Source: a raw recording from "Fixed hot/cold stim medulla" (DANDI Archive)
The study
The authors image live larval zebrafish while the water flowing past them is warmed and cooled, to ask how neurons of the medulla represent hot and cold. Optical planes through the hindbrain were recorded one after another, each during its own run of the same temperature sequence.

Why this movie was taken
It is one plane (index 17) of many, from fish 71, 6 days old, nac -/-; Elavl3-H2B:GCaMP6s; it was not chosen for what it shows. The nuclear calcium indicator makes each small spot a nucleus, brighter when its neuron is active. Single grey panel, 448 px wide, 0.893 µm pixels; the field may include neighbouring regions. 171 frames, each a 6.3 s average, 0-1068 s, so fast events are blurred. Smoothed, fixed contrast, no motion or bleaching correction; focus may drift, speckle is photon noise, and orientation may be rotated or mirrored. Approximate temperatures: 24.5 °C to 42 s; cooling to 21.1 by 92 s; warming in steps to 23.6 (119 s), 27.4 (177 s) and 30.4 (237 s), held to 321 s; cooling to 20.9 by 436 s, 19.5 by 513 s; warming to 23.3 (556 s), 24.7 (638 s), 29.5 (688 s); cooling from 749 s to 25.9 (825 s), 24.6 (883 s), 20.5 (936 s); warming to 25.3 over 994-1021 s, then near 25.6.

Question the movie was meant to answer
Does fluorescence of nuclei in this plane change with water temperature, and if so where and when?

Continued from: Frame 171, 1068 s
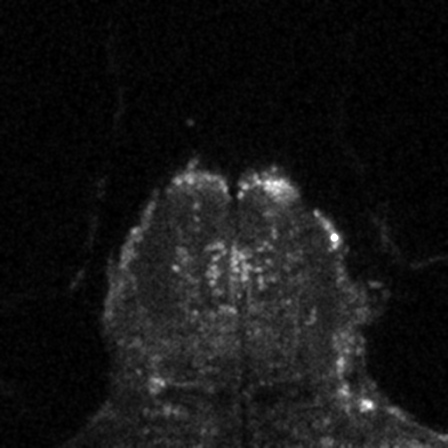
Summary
The larval medulla receives skin temperature signals through somatosensory pathways known from earlier work and passes them to premotor circuits; related work describes zebrafish neurons that encode both thermal cues and motor activity (PMC12151342). Nuclear GCaMP6s reports firing there as slow brightening. The lobes lie at the caudal end of this section.

Three kinds of change occur. A nucleus just off the midline, rostral to the columns, was bright at 258–371 and 735–804 s, in both heat periods and early cooling, and dark otherwise. Shared bursts lit a bilateral rostral field, both margins and a mirrored pair at 31, 63, 440, 452, 616, 905 and 930–936 s, while the midline columns largely kept their layout. A lateral-column neuron on the dim-lobe side joined many of these, at 31, 63–94, 408–421, 440–446, 905 and 930–955 s.

The section itself also shifted: a compact midline group with its sideways row (0, 163–276, 540–603, 647–748, 1005–1050 s) alternated with lengthwise columns. Firing cannot rearrange nuclei, so depth shifts explain those switches, but not the bursts.

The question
Yes for a few nuclei, with limits. The off-midline nucleus is the best case: it lit late in each heat period, stayed visible across depth shifts, and went dark near 26 °C in both coolings with the layout unchanged. A far-rostral lateral nucleus also rose in both heat periods, but outlasted them. The rostral field and both margins were brightest in the two deep cold phases, about 410–530 and 900–990 s, and weak in the heat. Most flares of the lateral-column neuron came in cooling, yet it also rose at 31 s at constant 24.5 °C and was modest in much of the steady cold. A lateral-margin neuron on the brighter-lobe side was intense at constant temperature, in cooling and in warming, so it is not a thermal responder. Only two heat periods were tested, and most other nuclei show no consistent response.

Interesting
1. Two mirrored nuclei rostral to the columns rise and fall together through the run (correlation about 0.95), often with the rostral field. They could be premotor cells driven by swim attempts that cold makes more frequent. Confidence: high for the shared rhythm, low for its cause. Test: record the tail during the same sequence, with constant-temperature controls.

2. The off-midline nucleus lights with a delay, about 20 s after the first hold begins and nearly 50 s into the second, and switches off only once the water has cooled about 4 °C. It could integrate heat over time. Confidence: moderate, from two cycles. Test: repeated heat steps of different length with a structural label to fix its identity.

3. The compact section returns during every warming phase, near 157, 540, 647 and 1005 s. Two other planes of this fish also switch sections in several of the same warming phases. Tissue, mount or stage may move with temperature, or the fish may struggle. Confidence: high for recurrence, low for mechanism. Test: image a calcium-independent label and beads through the same sequence, with and without paralysis.

